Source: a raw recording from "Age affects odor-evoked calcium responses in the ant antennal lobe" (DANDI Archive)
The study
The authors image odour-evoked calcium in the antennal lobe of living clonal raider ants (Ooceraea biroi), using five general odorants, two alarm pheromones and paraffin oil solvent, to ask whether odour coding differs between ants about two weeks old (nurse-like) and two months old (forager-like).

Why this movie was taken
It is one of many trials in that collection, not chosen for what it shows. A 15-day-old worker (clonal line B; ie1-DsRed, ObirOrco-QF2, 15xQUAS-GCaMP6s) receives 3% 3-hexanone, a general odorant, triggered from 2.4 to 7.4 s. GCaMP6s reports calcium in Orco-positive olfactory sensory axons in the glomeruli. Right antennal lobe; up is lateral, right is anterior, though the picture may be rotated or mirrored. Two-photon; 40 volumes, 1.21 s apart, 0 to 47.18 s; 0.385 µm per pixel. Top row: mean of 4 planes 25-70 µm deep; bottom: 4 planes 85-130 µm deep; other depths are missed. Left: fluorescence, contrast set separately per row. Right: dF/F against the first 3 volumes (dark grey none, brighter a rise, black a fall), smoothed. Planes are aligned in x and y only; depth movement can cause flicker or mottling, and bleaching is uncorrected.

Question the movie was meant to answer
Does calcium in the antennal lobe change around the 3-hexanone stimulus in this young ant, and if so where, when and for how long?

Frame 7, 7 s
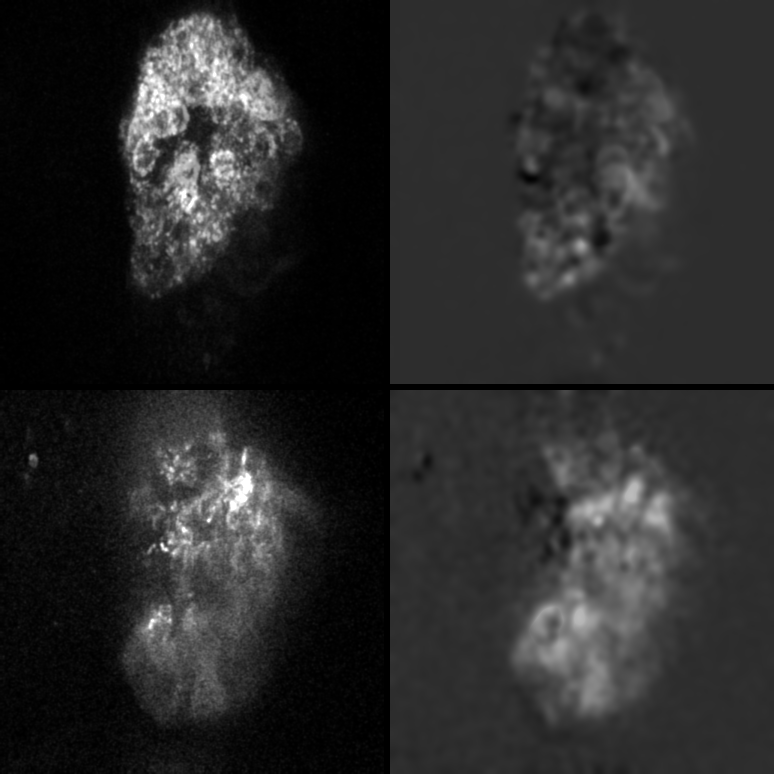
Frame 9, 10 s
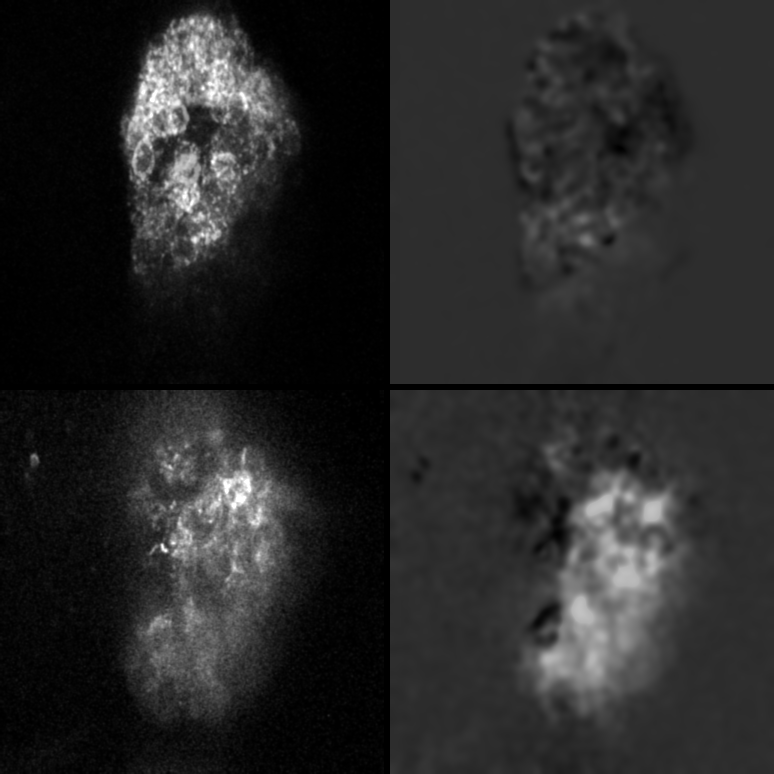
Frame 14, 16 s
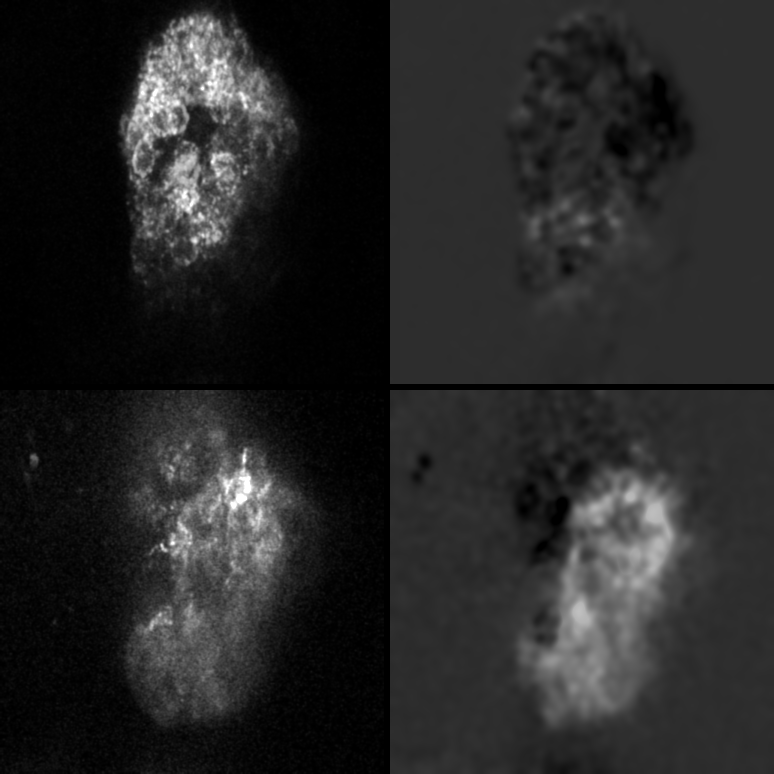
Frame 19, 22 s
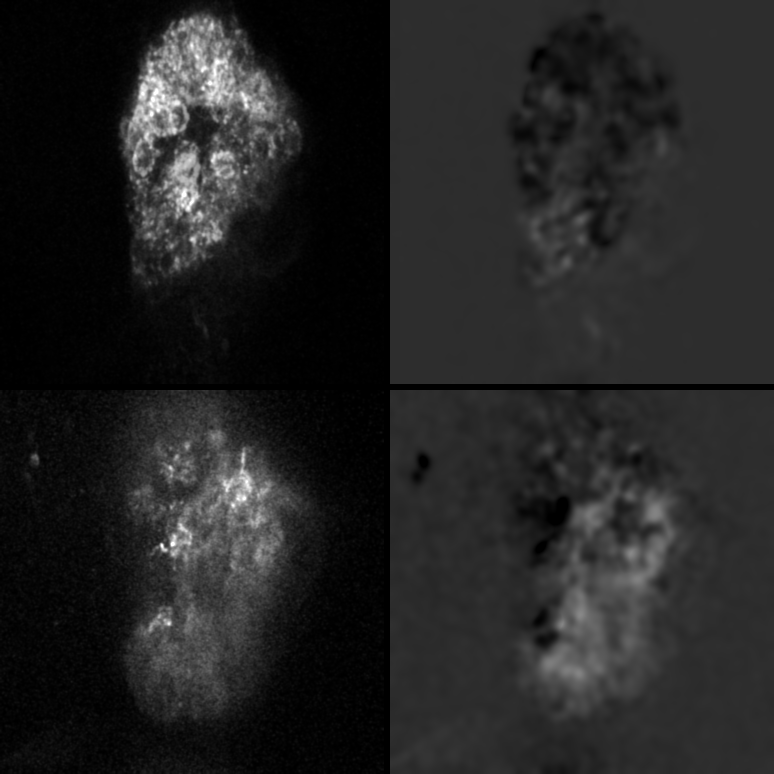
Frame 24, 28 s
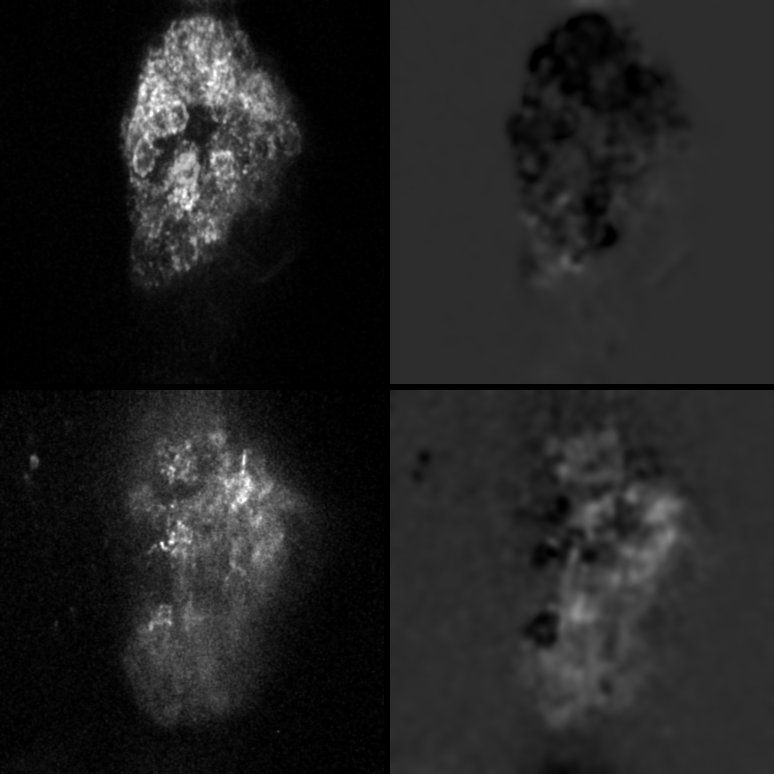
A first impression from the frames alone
Deep 3-hexanone rise peaks after nominal odour offset and outlasts it by about 20 s. Seen: dF/F builds from 5 s, is strongest at 8 to 12 s, after the pulse should have ended at 7.4 s, and wanes until about 30 to 34 s. The step up at 8 s comes with little anatomical change. Known: GCaMP6s decays over a second or a few, so indicator kinetics alone should not give a tail this long. Inference: lingering odour, persistent receptor or axon firing, slow terminal calcium clearance, or a depth offset could each contribute. The notes report the tail but leave its cause open. If neural, sensory input in this ant would carry an odour after-trace.

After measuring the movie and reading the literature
Ant smell-nerve calcium outlasts an odour puff
In this young ant the calcium signal in deep smell-nerve endings peaks a few seconds after a five-second puff of 3-hexanone should have ended and fades over about 20 to 25 seconds; a tail appears in all four 3-hexanone recordings examined from three young ants, but whether the nerves or lingering odour sustain it was not tested.

Three tests that the after-trace idea needs cannot be run here: odour concentration at the antenna, spikes, and paraffin oil. Depth registration is also impossible because each deep picture averages four planes. What follows shows that the tail is there, not why.

In this young ant the responding deep region climbs from 3.6 s, reaches +0.76 at 10.9 s, is +0.35 at 23 s, and is back near zero at about 33 s. Unresponsive pixels and superficial planes dim meanwhile, so bleaching works against the tail. To handle movement I asked how strongly the 3-hexanone map from the ant's other trial is present after removing motion patterns. It peaks at 9.7-10.9 s and decays with a time constant near 16 s. On review I found the ethanol control partly circular, and repeated it on held-out frames: ethanol stays within 0.28, while the main movie reaches 1.4-2.0 and clears that range until about 31 s, also with motion patterns learned from its own late frames. The map match beats 1000 displaced maps through 30-35 s and not later. Averaging and depth shift make the jitter and could alter amplitudes, but are an unlikely source of the whole tail.

A tail is seen in 4 of 4 3-hexanone recordings from three young ants, with a post-offset peak in 3 of 4; the same-ant repeat peaks at 7.3 s. Only this ant's two trials were motion-corrected. Ant B is +0.64 to +0.67 at 17-21 s with its surface anatomy back in place. Ant C rises to +3.0 and is +1.4 at the end, but its anatomy never returns to baseline, so its size is uncertain. The one ethanol trial has no late tail. I claim nothing for older ants or other odours.

The cause is inferred. GCaMP6s decay alone is too fast (established knowledge). Variable, late peaks suggest odour that arrives late and lingers; the valve switch has a 3 s delay and no odour sensor is mentioned in the passages read. Fly sensory neurons can also keep firing after intense, measured pulses, and fly ORN axons show prolonged calcium, so a neural share is plausible.

The source paper is the nearest known work. It takes peaks over frames 9-14, about 9.7-15.7 s here, integrates to frame 40, and reports slower 3-hexanone decline in one glomerulus of old ants. Camponotus projection neurons can peak after offset and return over seconds. What remains new is a duration and a motion check for a few recordings. The observation is sound and ordinary; a sensory after-trace is unproven.

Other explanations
1. Depth movement or bleaching makes this movie's tail: about 7%. For: visible jitter; averages of 4 planes cannot be registered in depth; removing 6 modes lowers the peak weight from 2.4 to 1.65; ethanol weight strays to 0.28 held out. Against: tail well above that range to about 31 s, null-beating map match, unresponsive pixels falling.
2. Persistent receptor/axon firing or slow calcium clearance is the main cause with odour gone promptly: about 30%. For: sustained firing after strong pulses in fly OSNs; decay differs between two trials of one ant. Against: no odour or spike measurement, and peaks at 7.3, 10, 12 and 18 s fit variable stimulus arrival as well.
3. GCaMP6s decay alone: under 5%. Tau of 11-16 s exceeds its known decay of a few seconds, and the signal still climbs after nominal offset.
4. Valve, airflow or solvent: about 3-5%. For: shared early blip at 2.4-3.6 s; paraffin oil not seen. Against: no late tail in the one ethanol trial, same solvent and valves.

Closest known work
Nearest: PMC11265976 (opened): same preparation, odour and dataset; scores a post-offset peak and AUC to frame 40, and reports slower 3-hexanone decline in PGb of old ants. What is left as new: only a measured duration (about 20-25 s past nominal offset at 3%) and a motion check.
PMC2841603 (opened): Camponotus fellah projection neurons; some responses peak after the stimulus ends and many return over several seconds, odour information up to 5 s later; different species, cell type, 1 s pulse, shorter tail.
PMC5960692 (opened): Drosophila ORN axons show 'prolonged' responses after 10 s odour with PID-checked pulses, mostly at baseline within the 20 s recording.
PMC4994068 (opened): Drosophila OSNs keep firing after intense pulses, sharpened at terminals by GABA receptors; PID measured; tail of seconds, spikes and voltage.
PMC3499765 (opened): receptor-dependent OSN kinetics, background only.
PMC3121771 (opened): no relevant passage found.
PMC11449909 (not opened, abstract only): offset coding in moth ORNs.
Hart et al. 2023, ref 18 of the paper: not reached; the id I guessed was not in the collection.

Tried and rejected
Measurements against my reading: ethanol is flat only to +/-0.23-0.28 when held out, and uncorrected drifts to -0.6; six modes cut the main peak weight from 2.4 to 1.65; the repeat's raw trace falls below zero by about 27 s and its peak is not post-offset; the repeat's 24-30 s map matches its own early map at only 0.45; ant B's responding pixels were picked on moved frames (correlation 0.87-0.90) and its 'unresponsive' pixels drift to +0.2; ant C's anatomy never returns and even its unresponsive pixels reach +1.0; the main map at 36-47 s is not above null.
Rejected: depth drift as the whole cause; the idea that the repeat lacks a tail. Exponential fits with free offset hit their bounds and are unused. Main-movie window maps share one baseline, which inflates their mutual correlation (0.88 for 10-15 vs 24-30 s, floor 0.26-0.34); the independent repeat map is used instead.
Projection and averaging: the dF/F panel is smoothed and damped, so I measured the fluorescence panel; each deep image is a mean of 4 planes 15 um apart, which depth motion can brighten or dim, as the jitter shows, but cannot readily explain a 20 s odour-specific map.

